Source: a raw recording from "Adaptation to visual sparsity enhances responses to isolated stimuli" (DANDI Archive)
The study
The authors image genetically targeted neurons of the motion-vision pathways in the optic lobe of living, head-fixed Drosophila while the fly views light and dark patterns. They ask whether and how these neurons adapt to stimulus sparsity, that is, whether contrast changes are rare and isolated or dense. The optic lobe is built of repeating columns; neighbouring columns serve neighbouring points of the visual field.

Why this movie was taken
It is one of many recordings collected across ON (brightening) and OFF (darkening) pathway cell types; nobody chose it for what it shows, so it may be uneventful. Mi1 neurons (ON-pathway medulla cells) express jGCaMP7b (R19F01 driver; brighter = more calcium) in a female 2-7 days old. One two-photon plane. Top: fluorescence. Bottom: change from each pixel's median in this clip (grey none, white brighter, black dimmer). One minute, starting about 1.4 min into a 15 min recording; four raw frames averaged, about 0.31 s per frame (stated 13 frames/s; the file also carries a conflicting rate of 3). Smoothed, background subtracted, fixed contrast; bleaching uncorrected. Stimulus identity and times, scale and orientation are not recorded. Speckle is photon noise; paired black and white edges may be tissue motion; faint stripes may be stray stimulus light.

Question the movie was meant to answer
Does calcium in Mi1 neurons change during visual stimulation, and if so where, when and in which direction?

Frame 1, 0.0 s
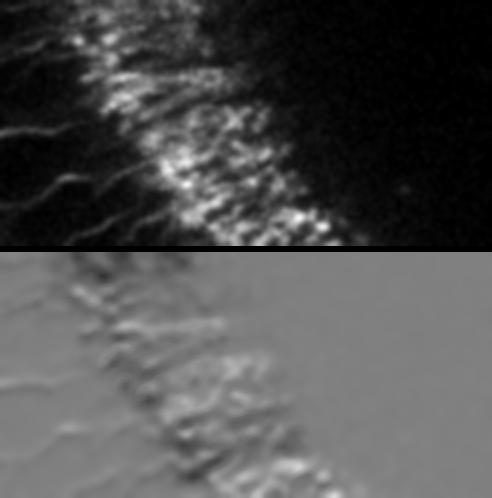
Mi1 neurons, one per column, carry brightening signals through the medulla. From other work, photoreceptors drive lamina cells such as L1; L1 releases glutamate, which inhibits Mi1, so when light hyperpolarises L1, Mi1 is released from inhibition and depolarises. Calcium then enters its terminals and promotes acetylcholine release onto T4, the first direction-selective ON cells. jGCaMP7b reports that calcium, lagging and smoothing the voltage. The experiment asks whether this response depends on how dense or sparse contrast changes are.

Here the Mi1 arbors form a slanting band of bright, knotted neuropil, with two rows of varicosities in places that are probably different medulla layers. Thin neurites join one side, probably fibres from cell bodies outside the plane; the other side holds almost no labelled processes.

Calcium is not uniform relative to the clip median. One narrow process crossing the band, a cluster of arbors midway along it and the arbors at one end are brighter, while those at the other end are dimmer. That is compatible with separate columns seeing different light levels, but paired bright and dark edges suggest the tissue is also slightly displaced. One frame cannot separate a visual response from movement.

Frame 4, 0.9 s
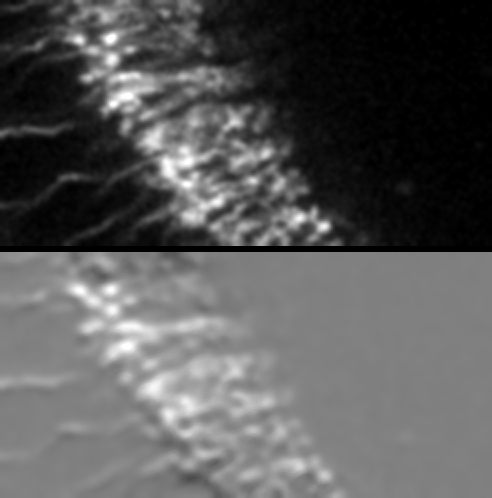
A rise in calcium passes from one group of Mi1 columns to the next, starting at the end of the band that was already bright at 0.0 s. Arbors near that end brighten by 0.3 s, those midway peak around 0.6 s, and by 0.9 s the strongest increase has reached the columns toward the opposite end, while the first group is already fading. This order argues against displacement as the main cause, since whole arbors gain signal in sequence on top of the paired edges, so the earlier ambiguity is partly resolved.

Because neighbouring columns serve neighbouring points in space, the simplest reading is that a bright edge or bar is crossing the visual field, releasing each column in turn from L1 inhibition; without stimulus times this is inference. Spread from cell to cell is less likely, as Mi1 is driven mainly within its own column. Both rows of varicosities brighten together at this time resolution, most strongly on the neurite side, which is probably distal medulla.

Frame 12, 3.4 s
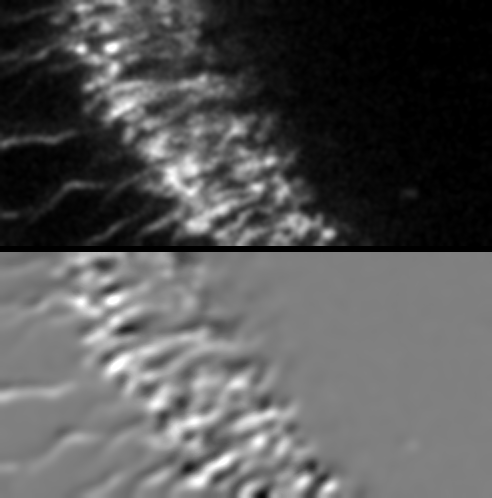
Mi1 calcium completes its wave and falls back, at different speeds along the band. The last columns, at the late-responding end, peak at 1.2 s as the rest fade. The broad excess is slight by 2.2 s, and the columns that rose first are then back at median, as expected if each column has its own brief response. Probably, once the bright feature passes or the response adapts, L1 glutamate inhibits Mi1 again, calcium channels close and pumps clear the calcium. jGCaMP7b unbinds slowly, so the voltage response was probably shorter than this fade.

By 3.4 s arbors and incoming neurites have shifted together along the band, leaving bright and dark edges side by side. The brain has moved, perhaps because the fly contracted muscles in its head. Followed to their new positions, neurite-side arbors from midway to the late-responding end remain about 15 to 25% above median, while those at the early-responding end are at median. Calcium may therefore stay modestly raised in those columns, though a depth change could contribute. There is no clear second wave.

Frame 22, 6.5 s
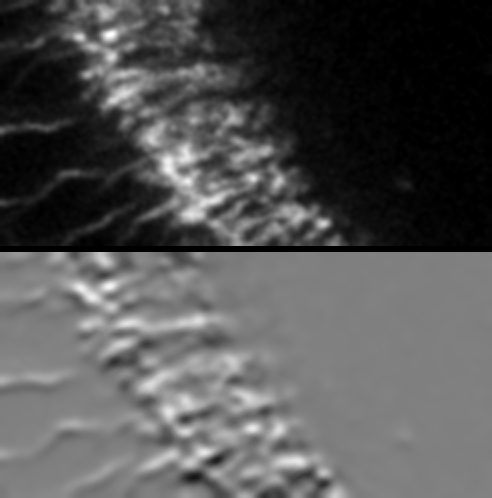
Movement of the brain, more than calcium, dominates this interval. The Mi1 arbors and their incoming neurites stay displaced together until about 4.3 s, return near their usual position by 4.9 s, then shift the opposite way between 5.8 and 6.5 s. Neurons cannot rearrange this fast as a group, so the whole optic lobe is probably being pushed and released, perhaps by head muscles or by the fly struggling.

The quiet period between the shifts gives the cleaner view of Mi1 activity. At 5.5 and 5.8 s, arbors midway along the band carry a faint, diffuse excess without paired dark edges, so calcium there may be slightly raised. That would fit weak release from L1 inhibition in a few columns, but it is much smaller than the first wave and shows no convincing sequence. A slight change of focal depth could also produce it. By 6.5 s, renewed displacement hides whether this signal grows or fades.

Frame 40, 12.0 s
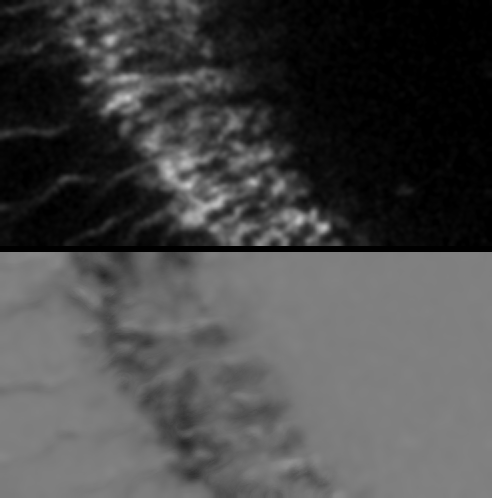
A second rise in calcium crosses the Mi1 columns, this time in the opposite direction, and then the whole band brightens and dims together. By 8.0 to 8.3 s, as the displacement eases, arbors from midway toward the early-responding end are about 20% above median. At 8.6 s the strongest increase is at the late-responding end, at 8.9 s it is midway and at 9.2 s it has reached the early-responding end, where neurite-side arbors are about 30% up while the late-responding end is back at median. The reversed order fits a bright edge or bar crossing the same visual points the other way, and argues against a spreading wave with one fixed origin. All columns are at or below median by 9.8 s.

At 11.1 s nearly every column is about 20% above median within one time point, as a widespread flash of light would produce by relieving L1 inhibition everywhere at once. Calcium then falls just as evenly, passing median by 11.7 s and reaching about a quarter below it at 12.0 s. The arbors hold their positions, so this is probably a real fall: darkening would depolarise L1, whose glutamate would inhibit Mi1 and close calcium channels that are partly open at rest.

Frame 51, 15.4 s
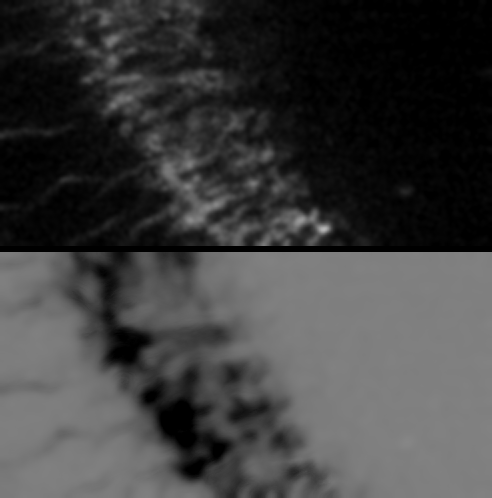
Mi1 calcium collapses across the whole band and stays low for more than three seconds. From the flash-like rise it falls along a smooth, decelerating course, with most of the loss complete within about 1.5 s, and fluorescence reaches about half its median by 14.2 s. All columns rebound together by roughly a tenth of the median at 14.8 s and are lowest at 15.4 s. In proportion both rows of varicosities lose about equally, and inner arbors at the early-responding end lose least. The incoming neurites also drop by half, as expected if calcium falls throughout each cell.

The arbors hold their positions and stay sharp, and an isolated spot beyond the early-responding end does not dim, so displacement, focus or weaker excitation is unlikely. The shared rebound argues against bleaching. Sustained darkness in the fly's view would explain it: L1 would keep releasing glutamate and hold Mi1 hyperpolarised, probably reducing its excitation of T4. In other recordings Mi1 calcium rises at light onset, settles to a plateau and returns to baseline at light offset (PMC13211874), so this low state may be the unstimulated baseline rather than active suppression.

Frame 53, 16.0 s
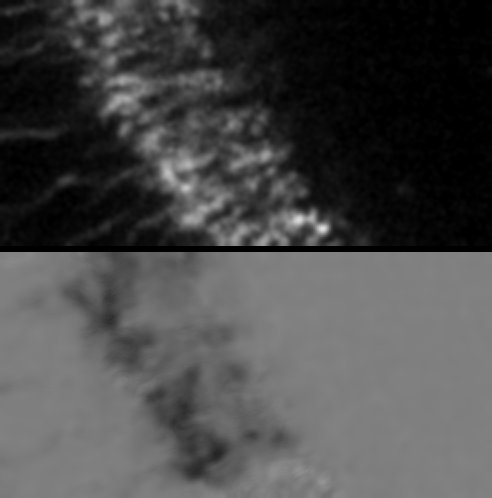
Nearly all Mi1 columns regain calcium together, reversing about half of the deep fall but not yet reaching their median. Most of the recovery comes within one time point, by 15.7 s, when the band climbs from about 48 to 73% of its median; by 16.0 s it is only at 76%. The first jump is somewhat larger toward the early-responding end, and the far late-responding end gains a little more by 16.0 s, so recovery is slightly uneven among columns. A widespread brightening probably hyperpolarised L1, cut its glutamate release and let Mi1 depolarise; jGCaMP7b can report calcium entry this quickly. The near-synchrony fits a shared luminance change better than a slow travelling edge.

The incoming neurites recover by the same proportion as the arbors, so calcium probably rises throughout the cells. The isolated spot beyond the band fades a little at 16.0 s, suggesting a small depth change, but the arbors remain sharp and the spot was steady while calcium was falling, so focus cannot account for the dip or most of its reversal. The residual deficit fits a calcium level still below that of the opening seconds.

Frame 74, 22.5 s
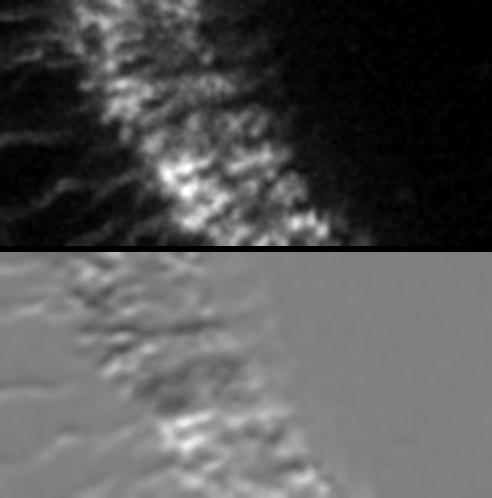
Mi1 columns now divide regionally: those toward the early-responding end, nearest the isolated spot, regain calcium while those midway along the band stay low. At 18.2 s nearly the whole band is still below median. By 18.8 to 19.1 s arbors nearest the spot are at or slightly above it with little displacement, while midway columns remain 15 to 30% low, the cleanest sign of a real, local gain. Both rows change at the same border, as expected if whole columns respond. At 21.5 s that end has slipped to about a tenth below median, while midway and late-responding columns are lower still. A patchy visual scene could do this, with brightening relieving L1 inhibition in only some columns, though a lasting tilt in focus could too.

Brain movement clouds the rest. Arbors and neurites shift together at 20.0 to 20.3 s, return by 20.9 to 21.5 s and shift again by 22.2 to 22.5 s. The neurite-side cluster just beyond midway toward the spot is then clearly brighter, with more gain than matching loss, but the spot has faded, so depth may have changed as well. The midway deficit persists through these shifts, so it is not simply displacement.

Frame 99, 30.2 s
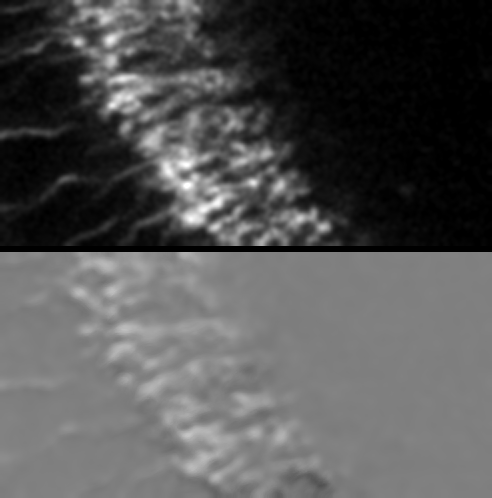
Mi1 calcium recovers from the earlier low state, dips, then rises across nearly all columns. The midway deficit lifts by 23.7 s while arbors toward the isolated spot stay raised through 24.9 s. With the arbors back in register at 26.5 s, the whole band is about a tenth below median. By 27.7 s it shows a diffuse excess of 10 to 20% in most columns on both sides of midway, reaching about 25% at 28.3 s on the neurite side. Paired edges are weak at these times and the incoming neurites rise with the arbors, as they did in the earlier changes, so this is probably a real, shared calcium rise. Widespread brightening that relieves L1 inhibition would explain it, and the midway recovery weakens the idea of a lasting focus tilt.

The brain is displaced near 24.6, 27.1 and 29.2 s, each time toward the spot and back within about a second, so a rhythmic muscle action in the head is possible. At 30.2 s most arbors are modestly bright. Only a small group of inner arbors nearest the spot is dim, as at 26.5 s, perhaps reflecting a darker visual patch or a depth difference.

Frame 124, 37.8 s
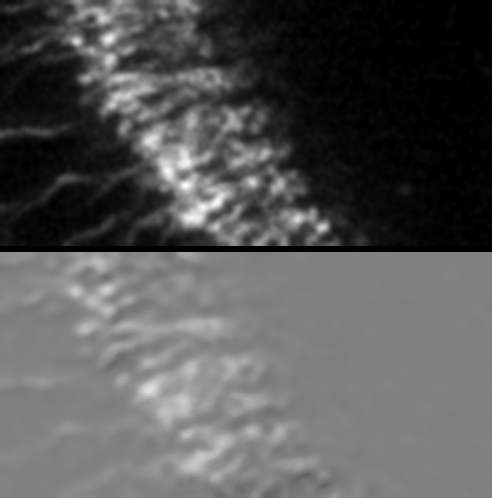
Mi1 columns in the half of the band nearer the isolated spot now swing repeatedly in calcium, while the other half stays mostly raised. With the brain near its usual position, the spot's half is slightly below median at 32.6 s and 17% below at 32.9 s, about 18% above at 35.4 s, low again at 36.6 s and raised at 37.8 s. The arbors stay nearly in register at these moments, so displacement alone cannot explain the reversals. The signal drops within about 1.2 s, so activity here could be faster than these time points resolve. Columns from midway to the late-responding end share the peak at 35.4 s, about 27% above median, but do not sink below it at 32.6 or 36.6 s. Calcium is probably following local brightening and darkening as L1 inhibition lifts and returns, on top of shared changes.

The brain keeps shifting toward the spot and back, near 31.4, 33.2 and 36.0 s, at intervals of about two to three seconds. Broad rises follow the first two within 0.6 s but not the third. Movement may therefore add to the signal, or the fly may be moving its retina across the scene; in other work retinal muscles shift receptive fields (PMC10103069). No wave along the band is evident.

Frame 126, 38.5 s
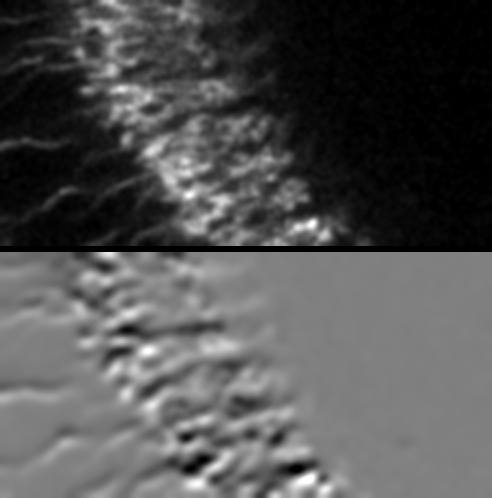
The whole brain shifts again, hiding most of what Mi1 calcium is doing. By 38.2 s the arbors and incoming neurites have moved together along the band, toward the isolated spot, and they move slightly further by 38.5 s. The broad calcium excess of 37.8 s gives way to paired gains and losses, as expected when bright processes vacate one place and occupy another. This is the same direction as the shifts of the previous ten seconds and comes about 2.5 s after the last, so a rhythmic push from head muscles remains the likely cause.

Followed to their new positions, neurite-side varicosities nearest the spot are about 10 to 15% below median by 38.5 s, while midway columns are close to it. The dimming could mean that L1 inhibition is returning and calcium is being cleared, continuing the earlier swings. However, the isolated spot fades and several neurites become sharper, so focal depth has probably changed too. The local dimming is not secure evidence of a visual response.

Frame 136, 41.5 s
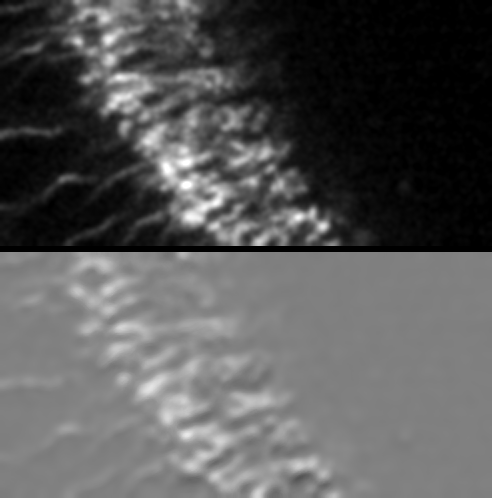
Mi1 columns from just past midway toward the isolated spot go through a low-calcium phase of about two seconds, then calcium rises across nearly the whole band. With the brain back in register at 39.4 and 40.0 s, those arbors lie below median in both rows, the inner row by up to a third just past midway and the neurite-side row by 10 to 20%, while columns toward the late-responding end stay near their median. The dimming called insecure at 38.5 s now looks more likely to be a real regional fall. Its fairly distinct border fits darkening in only part of the visual field, with L1 glutamate inhibiting just those Mi1 cells.

The brain shifts again at 40.6 and 40.9 s, yet the deficit remains visible through the paired edges. Between 41.2 and 41.5 s, with the arbors back in register, every part of the band rises together from slightly below median to about 15% above it. Widespread brightening probably relieved L1 inhibition everywhere. The incoming neurites rise too, consistent with calcium entering whole cells, while the isolated spot does not, so focus is an unlikely cause. No travelling sequence is visible.

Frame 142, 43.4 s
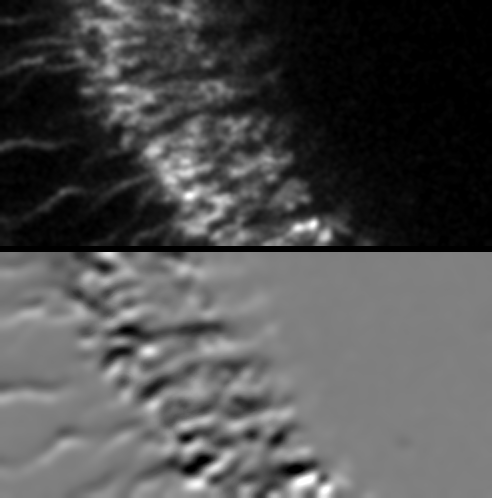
Mi1 calcium falls from the shared high, but columns fall at different times. Nearly the whole band is still raised at 41.8 s and weaker by 42.2 s. At 42.5 s, columns near the isolated spot have dropped below median, while midway columns and the opposite end stay slightly raised. The arbors remain in register, so this is probably a real regional difference, with L1 inhibition returning first where the scene darkened. At 42.8 s midway varicosities and those near the spot regain signal, while a small neurite-side patch beside the crossing process dips. That mixture could be local brightening and darkening, though one brief rebound could also reflect focus.

Brain movement then takes over. Arbors and neurites begin shifting together at 43.1 s and are strongly displaced toward the spot's end by 43.4 s. Some inner arbors there look much brighter, but a neighbouring arbor has blurred and the spot has faded, so depth changed too, and this gain is not secure evidence of calcium entry.

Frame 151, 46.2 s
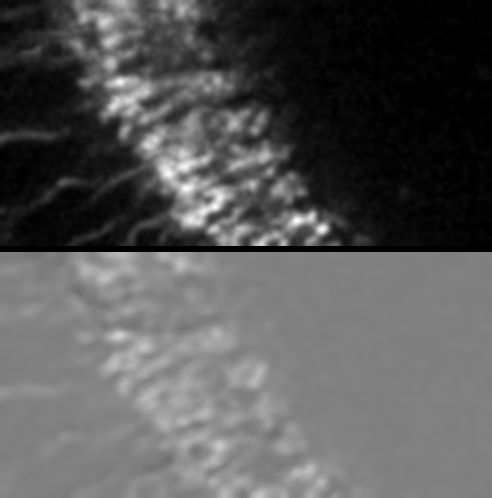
Mi1 calcium falls in a bounded group of columns midway along the band, then rises almost everywhere. With the brain back near register at 43.7 s, the whole band is about a tenth below median. The midway deficit deepens through 44.3 to 45.2 s, reaching about 30% in the inner row, whereas columns nearest the isolated spot begin recovering by 44.3 s and their neurite-side varicosities are slightly above median at 44.9 and 45.2 s. In the midway columns both rows darken, as expected if a dark patch in the scene strengthens L1 inhibition there. Toward the late-responding end the rows disagree: neurite-side varicosities are up to a fifth low while inner arbors are slightly raised, so layers may be regulated separately or cut from different columns. Opposite changes in adjacent places are hard to explain by a uniform focus change. Another brain shift at 45.5 to 45.8 s adds paired edges.

By 46.2 s, back near register, both rows exceed median by about 10 to 15% along nearly the whole band. Widespread brightening probably lifted L1 inhibition. This repeats the regional low and shared rise of 39.4 to 41.5 s, and again the rise comes with a brain shift, so stimulus-driven activity is favoured but a contribution from the fly's own movement remains possible.

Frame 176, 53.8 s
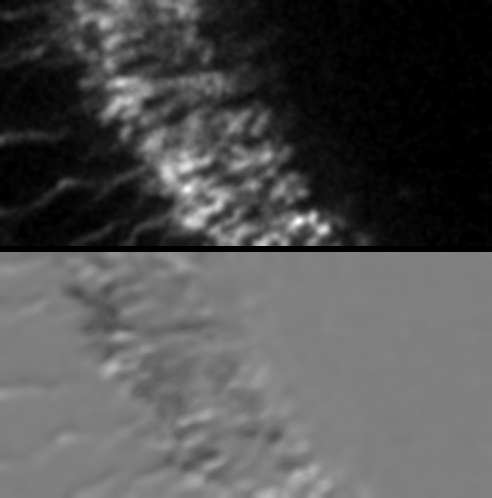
Mi1 columns pass through two shared high-calcium peaks, among the strongest of the minute, then fall unevenly. By 47.4 s both rows of varicosities brighten along the whole band, by about 20 to 40% on the neurite side and most midway. The excess weakens to about 10% at 48.6 s, dips just below median for one time point at 48.9 s, then returns within 0.3 s and peaks again at 49.8 s, about a quarter above median. It is small by 50.8 s and about a tenth above median at 51.4 s. The arbors stay in register throughout, and the incoming neurites rise and fall with them, by even more in proportion, so calcium probably changes throughout these cells. Repeated widespread brightening, each time relieving L1 inhibition, would explain separate peaks with a sharp trough better than one slow response.

By 52.6 s, after a brief brain shift, midway columns and part of the neurite-side row toward the late-responding end are about a tenth low, while inner arbors nearest the isolated spot are slightly raised. L1 inhibition has probably returned unevenly, as in the earlier regional lows. The deficit persists at 53.8 s, but paired edges along arbors and neurites show slight movement, so its apparent deepening is less certain.

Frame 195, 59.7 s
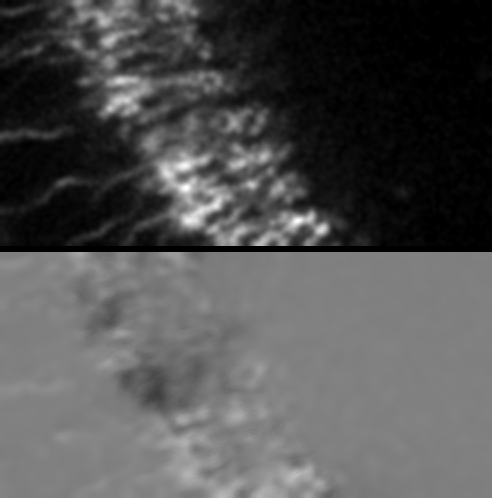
Mi1 calcium falls across most columns, then recovers unevenly, leaving a low patch midway along the band. At 54.8 s only midway and some neurite-side varicosities farther from the isolated spot are below median. By 55.7 s the deficit covers all but the columns nearest the spot, whose inner arbors are about a tenth raised, and at 57.8 s it is deepest, reaching a third or more in midway neurite-side varicosities while those inner arbors are near median. The incoming neurites dim with the arbors, as in the earlier fall, whereas the spot does not, so a uniform focus loss is unlikely. Brain shifts confuse 54.2, 56.6 and especially 57.2 s, but the deficit is present in register on either side. The midway deficit doubted at 53.8 s therefore now looks real.

By 58.8 s much of the band recovers; it dips again at 59.4 s, and by 59.7 s both rows toward the spot slightly exceed median, bordering the low patch sharply. Probably L1 inhibition spread as much of the scene darkened, then lifted only where it brightened. Over the minute, Mi1 calcium probably moved in both directions, sometimes in sequence along the band and often regionally; without stimulus times, linking this to vision or sparsity remains inference.

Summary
Mi1 neurons carry brightening signals. From other work, light hyperpolarises L1, less glutamate inhibits Mi1, and calcium entry promotes acetylcholine release onto T4; GABA also shapes ON responses (PMC6845231). An isolated spot beyond the early-responding end serves as the landmark.

A calcium rise of up to 30% or more passed along the Mi1 columns from the spot's end between 0.3 and 1.2 s, and a second passed the opposite way between 8.6 and 9.2 s, as if bright edges crossed the scene in both directions. After a synchronous rise at 11.1 s, fluorescence in arbors and incoming neurites fell to about half its median and stayed low until 15.4 s, then recovered half the loss within 0.3 s. Later calcium swung regionally, with shared highs near 28.3, 35.4, 41.5, 47.4 and 49.8 s, and lows toward the spot near 32.9 and 40.0 s and midway near 45.2 and 57.8 s. From about 24.6 to 45.8 s the brain shifted toward the spot and back every 1.8 to 2.8 s.

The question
Yes for calcium, but only by inference for vision. Mi1 calcium rises and falls, sometimes in sequence along the columns, sometimes across all of them and sometimes regionally. The two oppositely directed waves, the band-wide fall of about half at 11.4–15.4 s with its abrupt recovery, the twin peaks at 47.4 and 49.8 s and the bounded low patch at 57.8–59.7 s are the best evidence: the arbors are in or near register, and the isolated spot does not follow the band. The incoming neurites do follow it, so they are not a calcium-free control for focus. Neurite-side varicosities change somewhat more in most later swings, but both rows lose equally in the deep fall. Frames near 4.0, 38.5, 43.4 and 57.2 s mainly show movement. Without stimulus times, neither visual origin nor ON preference is established, and adaptation to sparsity cannot be judged. "Below median" need not mean below resting calcium.

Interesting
1. Neighbouring groups of Mi1 columns differ sharply (19.1, 40.0 and 59.7 s). This could reflect a patchy scene, or surround inhibition from brightened neighbours. The split is fairly secure, the cause is not. Map each column's receptive field, then compare small spots with larger discs.

2. The two rows of varicosities sometimes disagree: at 45.2 s, toward the late-responding end, neurite-side varicosities are up to a fifth low while inner arbors are slightly raised, and at 40.0 s, just past midway, the inner row falls much further. Calcium may be regulated separately by layer, or the oblique plane may cut different columns. Confidence is low. Label single Mi1 cells and image their layers in volume.

3. Broad calcium excesses are present about 0.6 s after seven of the ten rhythmic brain shifts. In other work, flies move their retinas and so shift receptive fields (PMC10103069), so the fly might be sweeping its view, or movement might accompany arousal. Confidence is low, since depth changes or coincidence could explain it, and such a rhythm was not evident in one-minute clips from four other flies' Mi1 cells. Film the head and pseudopupil, and add a calcium-insensitive marker.

